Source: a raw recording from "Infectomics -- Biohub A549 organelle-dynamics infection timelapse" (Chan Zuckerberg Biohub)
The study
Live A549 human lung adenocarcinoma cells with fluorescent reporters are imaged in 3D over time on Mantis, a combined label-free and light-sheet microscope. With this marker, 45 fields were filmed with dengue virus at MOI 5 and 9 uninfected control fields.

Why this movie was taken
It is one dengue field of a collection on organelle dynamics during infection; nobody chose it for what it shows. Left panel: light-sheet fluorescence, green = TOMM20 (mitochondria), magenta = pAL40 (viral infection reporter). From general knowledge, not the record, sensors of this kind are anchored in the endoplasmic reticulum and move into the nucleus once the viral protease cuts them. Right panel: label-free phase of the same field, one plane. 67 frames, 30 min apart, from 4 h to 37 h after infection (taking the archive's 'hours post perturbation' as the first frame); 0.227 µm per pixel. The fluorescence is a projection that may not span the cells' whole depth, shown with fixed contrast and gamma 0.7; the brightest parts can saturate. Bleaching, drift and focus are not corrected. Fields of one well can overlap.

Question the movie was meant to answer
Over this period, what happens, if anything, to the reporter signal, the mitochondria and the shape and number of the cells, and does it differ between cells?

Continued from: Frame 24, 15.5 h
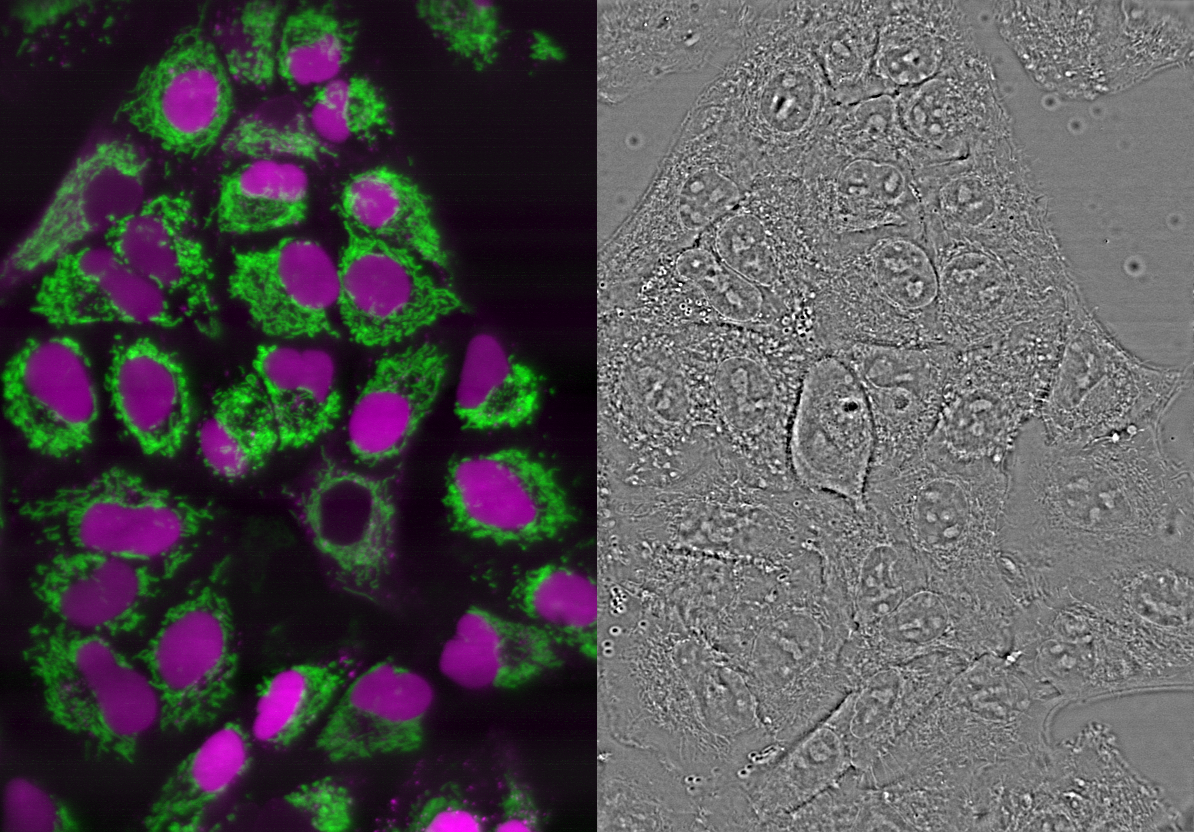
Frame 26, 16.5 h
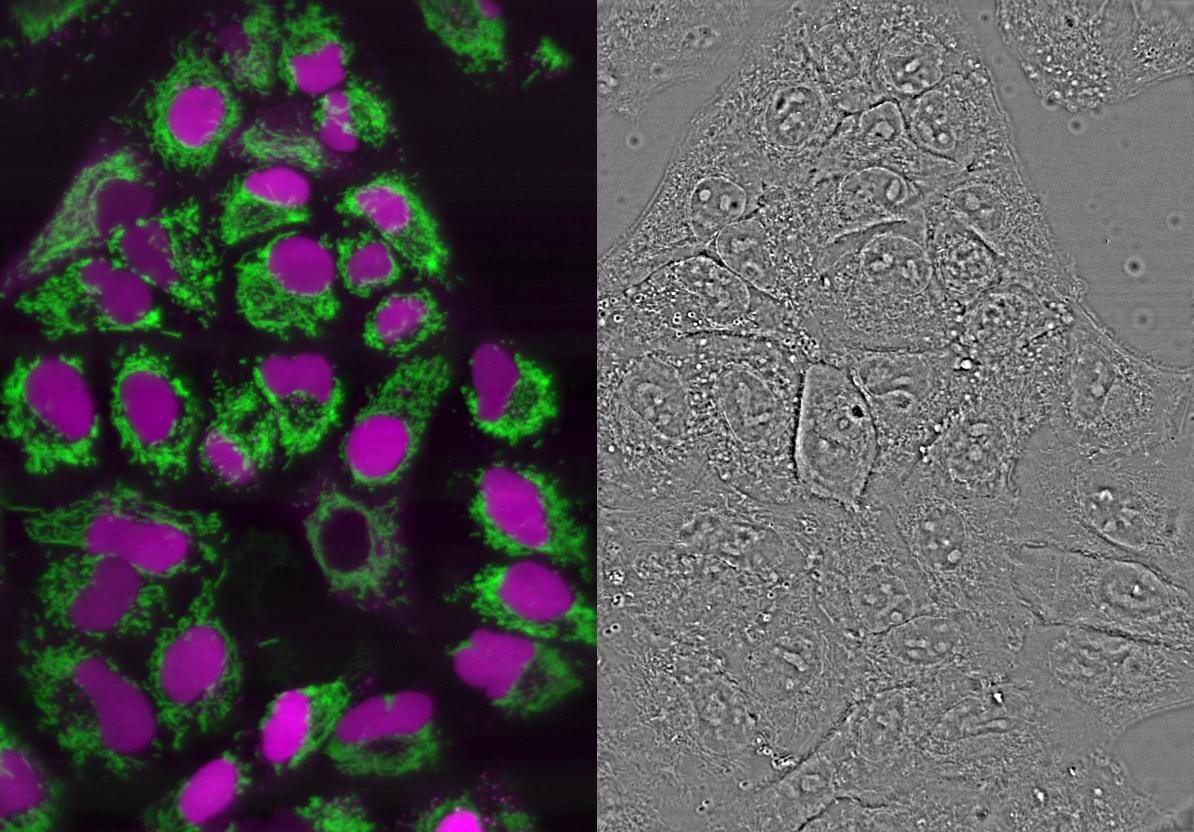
Another reporter-positive cell, on the right side of the island, passes through mitosis within an hour. Flat with a filled nucleus at 15.5 h, by 16.0 h it has rounded and its reporter has spread thinly through the whole cell. Its mitochondria have broken into short pieces that ring a clear central zone, where phase shows a granular band, probably the condensed chromosomes and spindle. By 16.5 h two small daughters sit apart, each with reporter back in its nucleus. This repeats the earlier pattern: the soluble reporter pool returns quickly, and mitochondrial fragmentation here belongs to division rather than to viral damage.

The vacuolated central cell keeps its thick margins and a reporter-filled nucleus, so its contraction has lasted too long to look like ordinary mitotic entry; partial detachment or pressure from neighbours is possible.

In the notched lower-right daughter the nuclear cleft deepens at 16.0 h and then partly relaxes, so the nucleus is being deformed, not fragmenting. The spindle-shaped cell still excludes reporter, with mitochondria threadlike. No cell is visibly dying.

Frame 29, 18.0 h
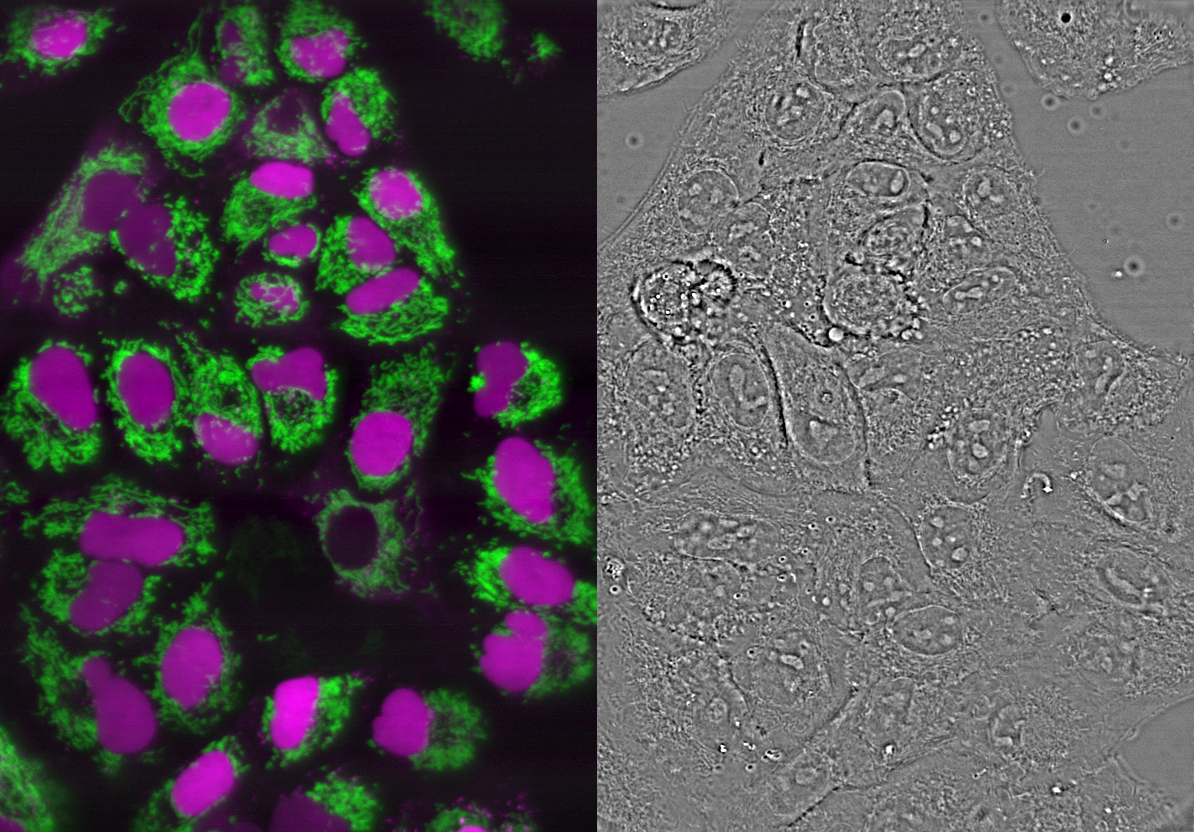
Reporter-positive cells still cycle. The large central island cell keeps a filled nucleus at 17.0 h, rounds by 17.5 h with reporter dispersed and mitochondria in short pieces, and by 18.0 h is two small daughters with reporter-filled nuclei. A left-island cell contracts at 17.0 h and is spherical with little visible reporter at 17.5 h. At 18.0 h it is lumpy and blebbing, without a clear refilled nucleus. Late division is likely, since the central daughters bleb too, but early death remains possible.

A late responder appears: the upper-left wedge-shaped cell's nucleus, no brighter than its cytoplasm until about 16 h, is 1.4 times brighter by 17.5 h without division.

The right-island daughters respread, their mitochondria lengthening into threads. The vacuolated cell elongates without dividing, and its mitochondria further close the gap, so it is recovering rather than failing.

Several nondividing cells hold kidney-shaped or lobed nuclei, some indented toward mitochondria-rich cytoplasm. In Zika- and, more slowly, dengue-infected cells a ring-shaped juxtanuclear viral compartment forms, and with Zika it bends the nucleus into a bean (PMC8699624). But uninfected fields here contain similar nuclei, so crowding or the centrosomal region suffices. The spindle-shaped cell still excludes reporter.

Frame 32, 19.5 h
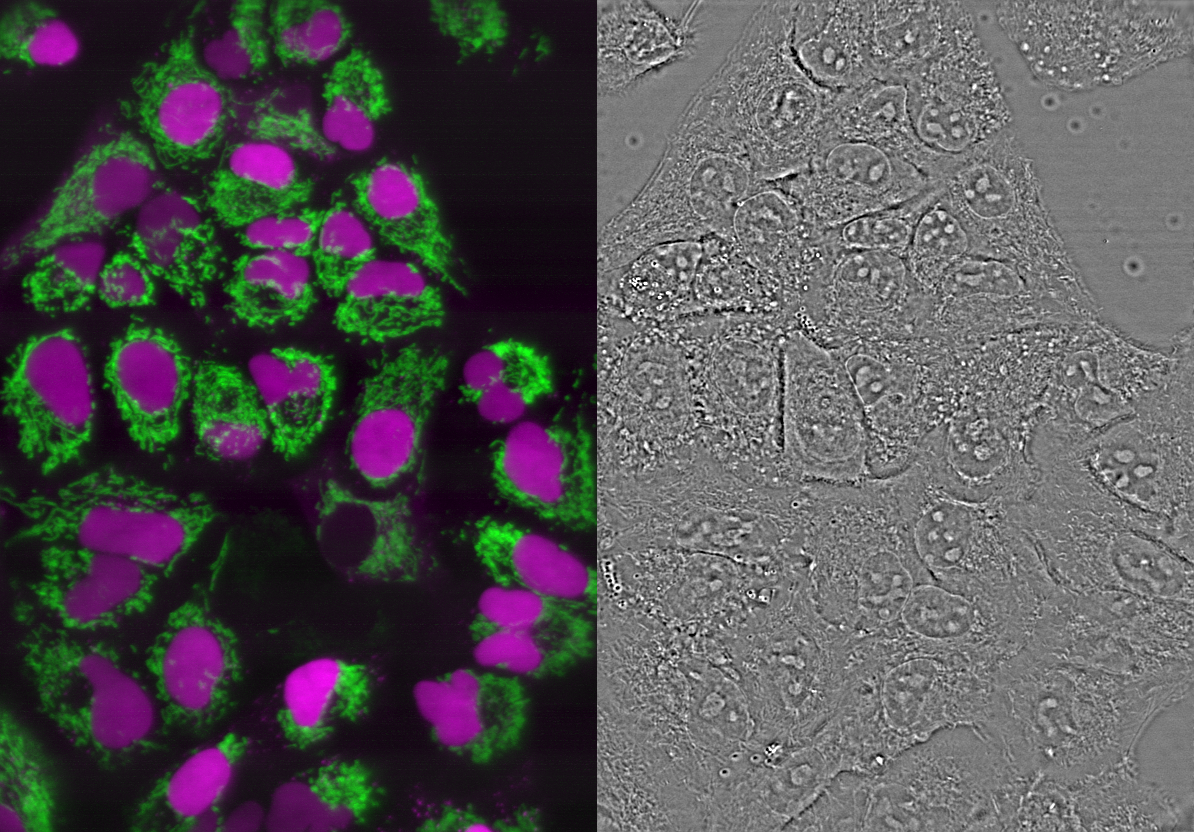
The left-island cell was dividing, not dying: by 18.5 h it has resolved into two small daughters, and both hold reporter-filled nuclei as they flatten by 19.5 h. Its blebbing at 18.0 h was therefore late division. The central daughters also respread, with mitochondria wrapping their nuclei. Beside the left pair, the wedge-shaped late responder keeps filling without division, its nucleus about three times brighter than its cytoplasm by 19.5 h, some ten hours after the first cells.

Nuclear deformation outside mitosis is also marked. Near the right edge, one daughter's notched nucleus becomes two nearly separate lobes by 18.5 h and stays so. A cell on the right of the island follows by 19.5 h, and a lower-right nucleus becomes multilobed. These cells stay flat and keep reporter inside, so this is not envelope breakdown; thin bridges may still join the lobes. Clefts tend to face a mitochondria-rich region, sometimes a ring with a sparse centre, perhaps the centrosome and Golgi or a replication compartment. Lobed, reporter-dark nuclei also occur in uninfected fields of this experiment, so lobing alone does not mark infection.

The spindle-shaped cell still excludes reporter and keeps a smooth, round nucleus. Mitochondria remain mostly threadlike.

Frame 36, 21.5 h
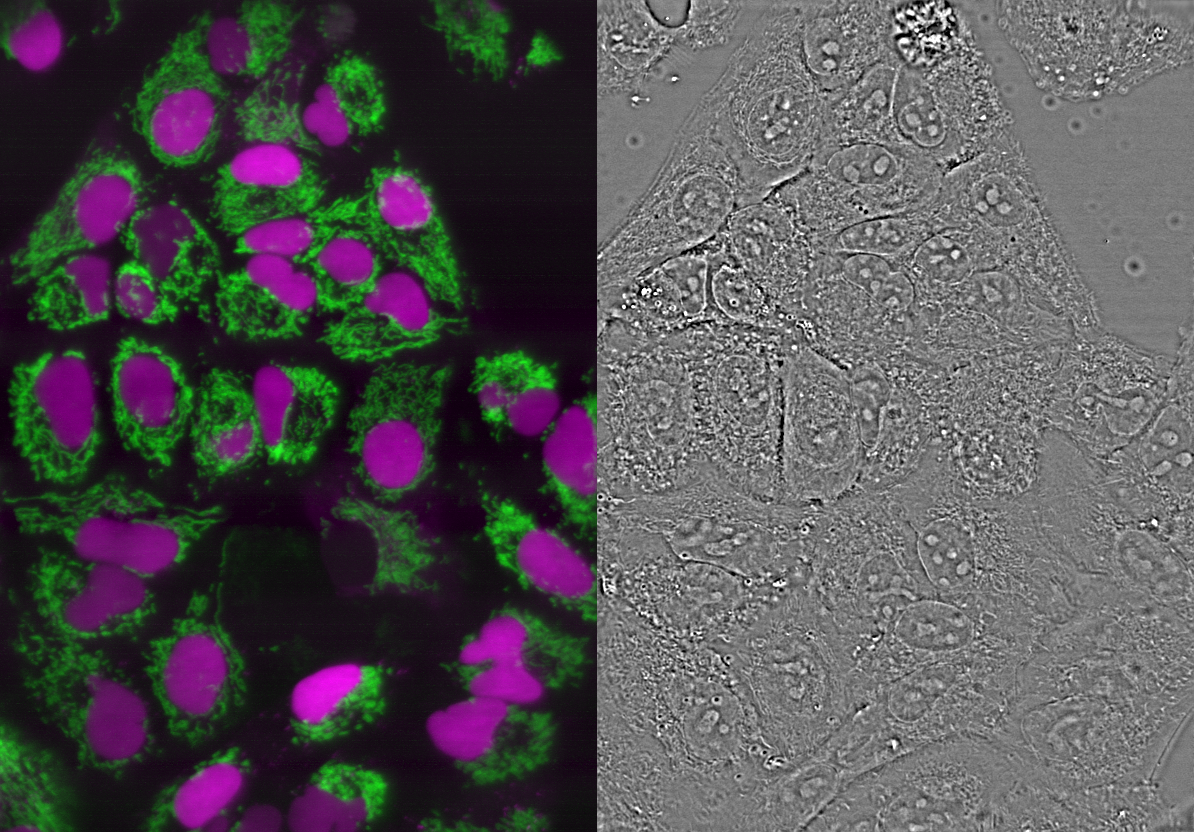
The first cell likely to be dying appears at the top of the island. Its reporter-filled nucleus is still present at 20.5 h. By 21.0 h the cell is a heavily blebbing mass, and by 21.5 h a compact, granular body with only a faint haze of both markers. Apoptosis fits this abrupt collapse best, but a blebbing cell here has already proved to be dividing, and a rounded cell can rise out of the projection, so refilled daughter nuclei must be ruled out.

Nuclear deformation continues, and it is dynamic. A central island nucleus goes from heart-shaped to a narrow crescent, pushed aside by a ring of mitochondria with a sparse centre, which strengthens the idea of something occupying that space. The lower-right multilobed nucleus smooths into a bean shape, while its neighbour gains a new notch. Reporter stays confined to these nuclei, so their envelopes still hold it.

The spindle-shaped cell still excludes reporter, and mitochondria remain largely threadlike.

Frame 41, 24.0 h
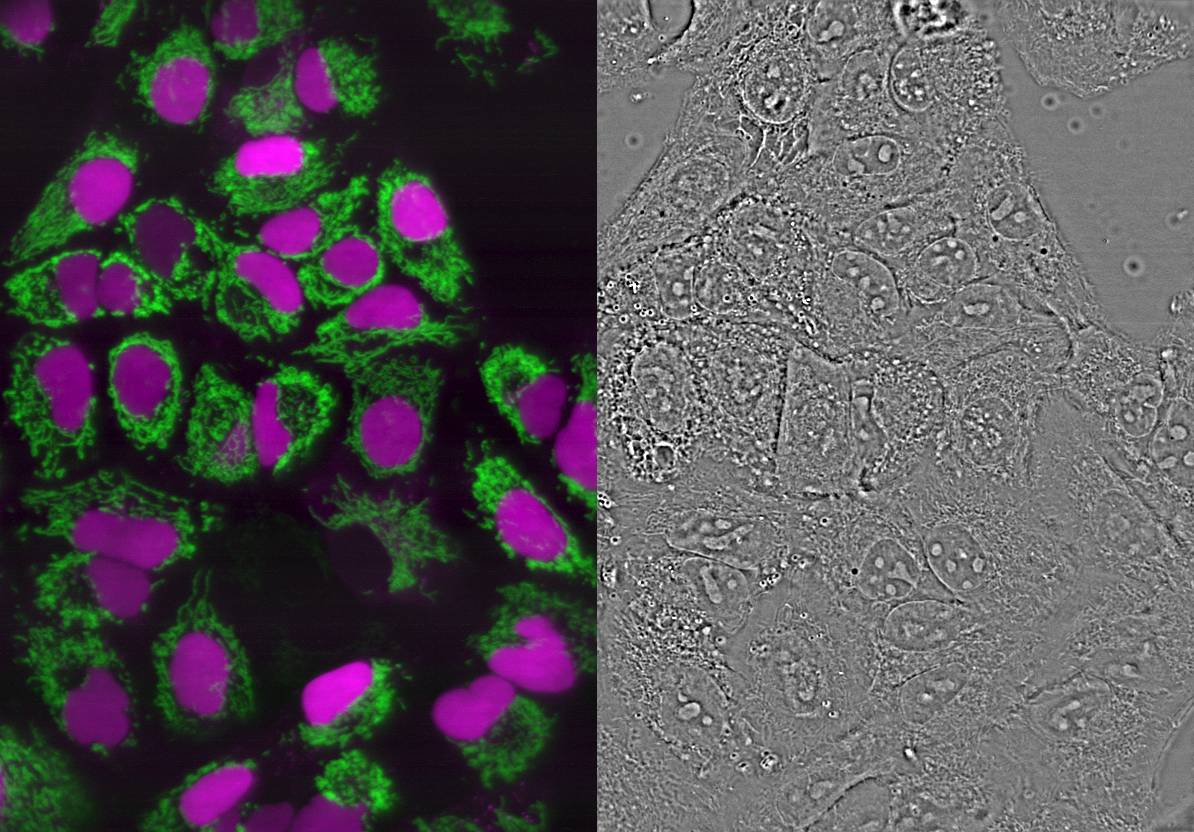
The island has settled into a period with no visible division in these two and a half hours, after repeated mitoses earlier. Contact, the clustered timing of earlier divisions or infection could each explain the pause, and one field cannot separate them. The rounded cell at the top stays a compact, granular body without refilled daughter nuclei, so death now fits better than late mitosis.

Nuclear deformation persists but keeps remodelling. In the lower-right cell, nearly separate lobes close into one horseshoe-shaped nucleus, arguing against nuclear breakup. The upper-right island nucleus smooths from two lobes to a half-moon, while the central crescent stays pressed beside its sparse-centred mitochondrial ring, as if by a stable juxtanuclear structure.

Upper-left island cells pull in, leaving retraction fibres, and a left-edge cell becomes strongly vesicular in phase by 24.0 h, perhaps vacuolation under stress. Both still have reporter-filled nuclei and extensive mitochondria. The spindle-shaped cell still excludes reporter.

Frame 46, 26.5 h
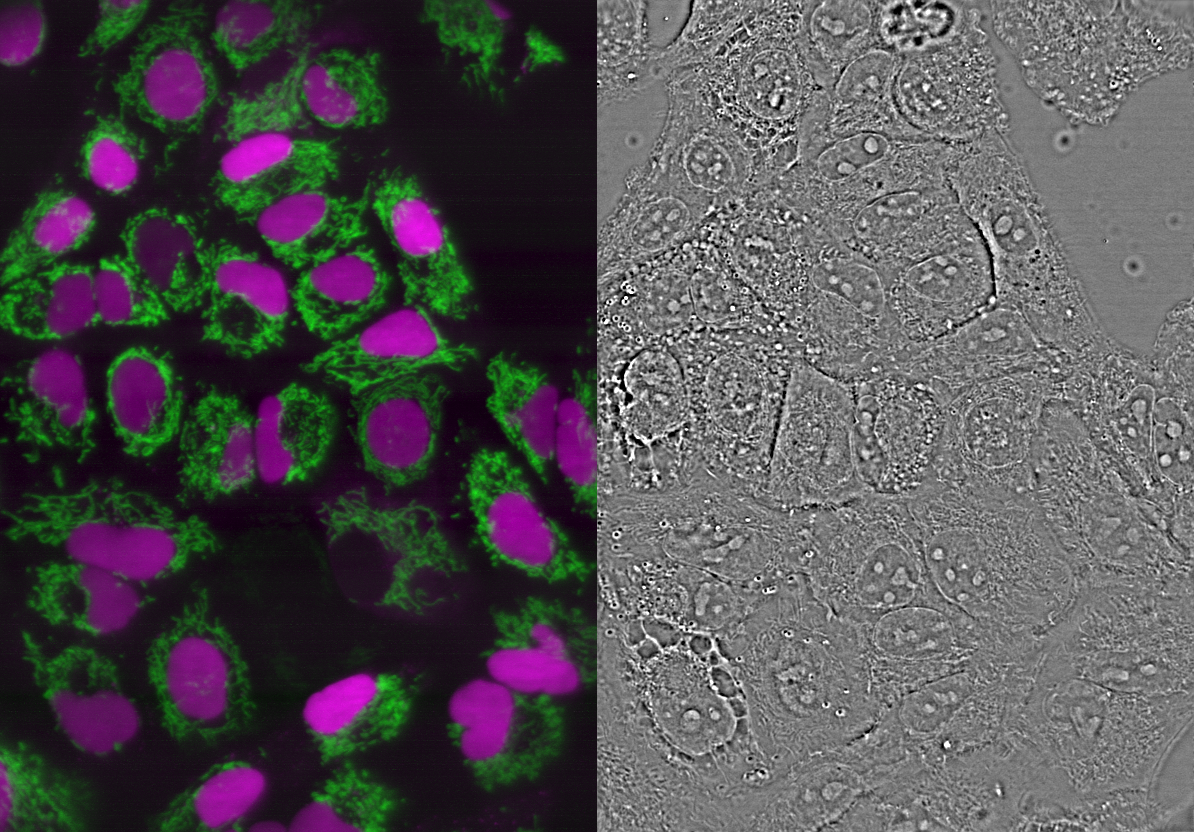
Division has resumed, so the pause noted at 24.0 h was not a lasting arrest. The dividing cell is the late responder on the island's upper-left edge, whose nucleus had been filling with reporter since about 17.5 h and by 23.5 h was nearly nine times brighter than its cytoplasm. Flat at 24.0 h, it is round on retraction fibres at 24.5 h. Phase shows its chromosomes aligned as a metaphase plate, while the reporter is diffuse and the mitochondria are short pieces. By 25.0 h it is two daughters, and by 25.5 h both nuclei have refilled. Mitosis a day after exposure thus happens in a cell activated for only about seven hours, and does not show that long-activated cells still cycle.

Elsewhere the change is slower. A lower-left cell progressively draws in its margin, opening lacy, fibre-spanned pockets around its body by 26.5 h. Retraction from neighbours fits this, though large vacuoles could contribute. The left-edge cell does much the same. Both keep intact, reporter-filled nuclei and mitochondria, so this is stress or loosening adhesion rather than death.

Sparse-centred mitochondrial rings become clearer beside indented nuclei in the island, still consistent with a juxtanuclear structure. The spindle-shaped cell still excludes reporter, and its mitochondria remain threadlike.

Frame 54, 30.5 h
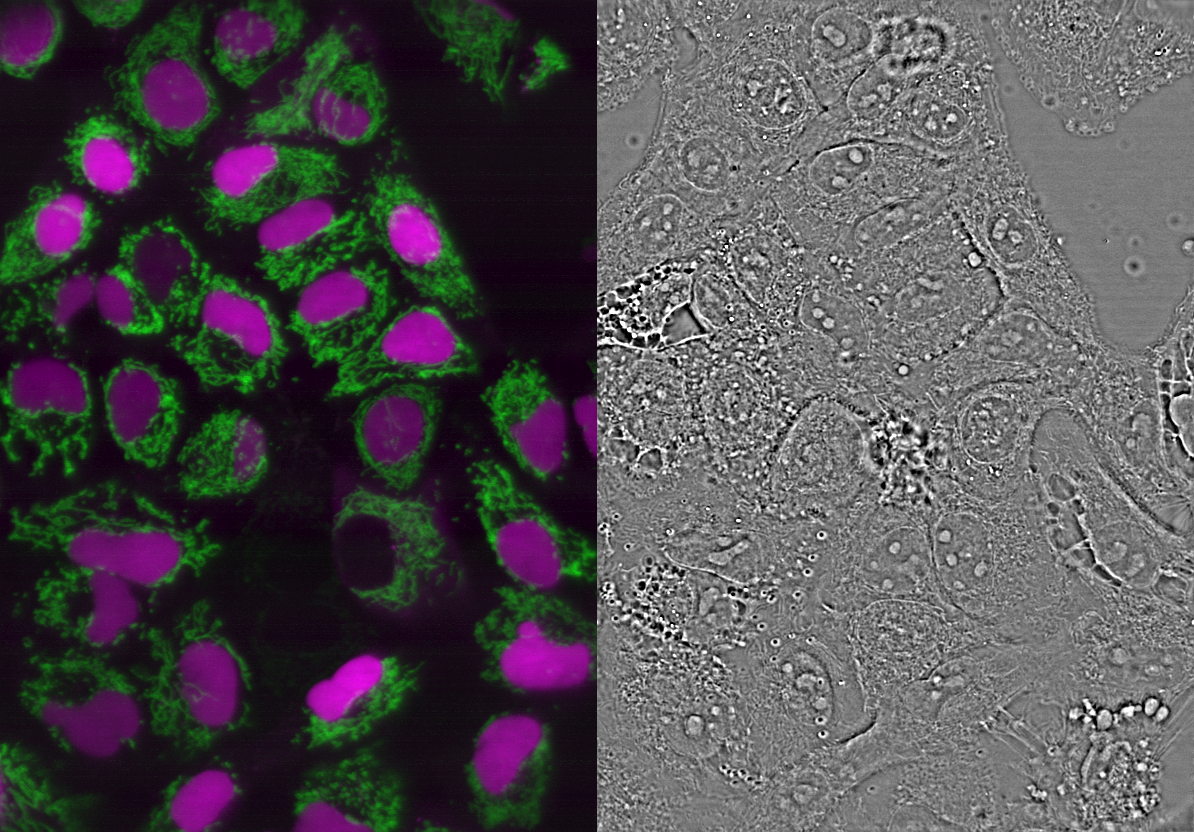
A second cell has probably begun to die: the central island cell whose crescent nucleus lay beside the sparse-centred mitochondrial ring. At 29.0 h it still held nuclear reporter and a dense mitochondrial network, but by 29.5 h phase shows a blebbing mass in which nuclear reporter is gone and only scattered mitochondrial pieces remain, and by 30.0 h almost no fluorescence is left. A switch to apoptosis this abrupt, with mitochondria breaking up only as the cell collapses, matches the first death. Rounding out of the projection for late division is still possible, though no refilled daughters have appeared by 30.5 h. Its similarly activated neighbour survives, so reporter activation alone does not set the time of death.

Near the lower-right corner, a cell contracts onto retraction fibres and blebs by 30.5 h with reporter still in its nucleus, so this is stress or early death, or a prelude to division.

The lower-left cell closes its lacy pockets while similar ones open at the left and right edges, so this loosening is reversible. No cell completes division. The spindle-shaped cell still excludes reporter, and mitochondria in surviving cells remain threadlike.

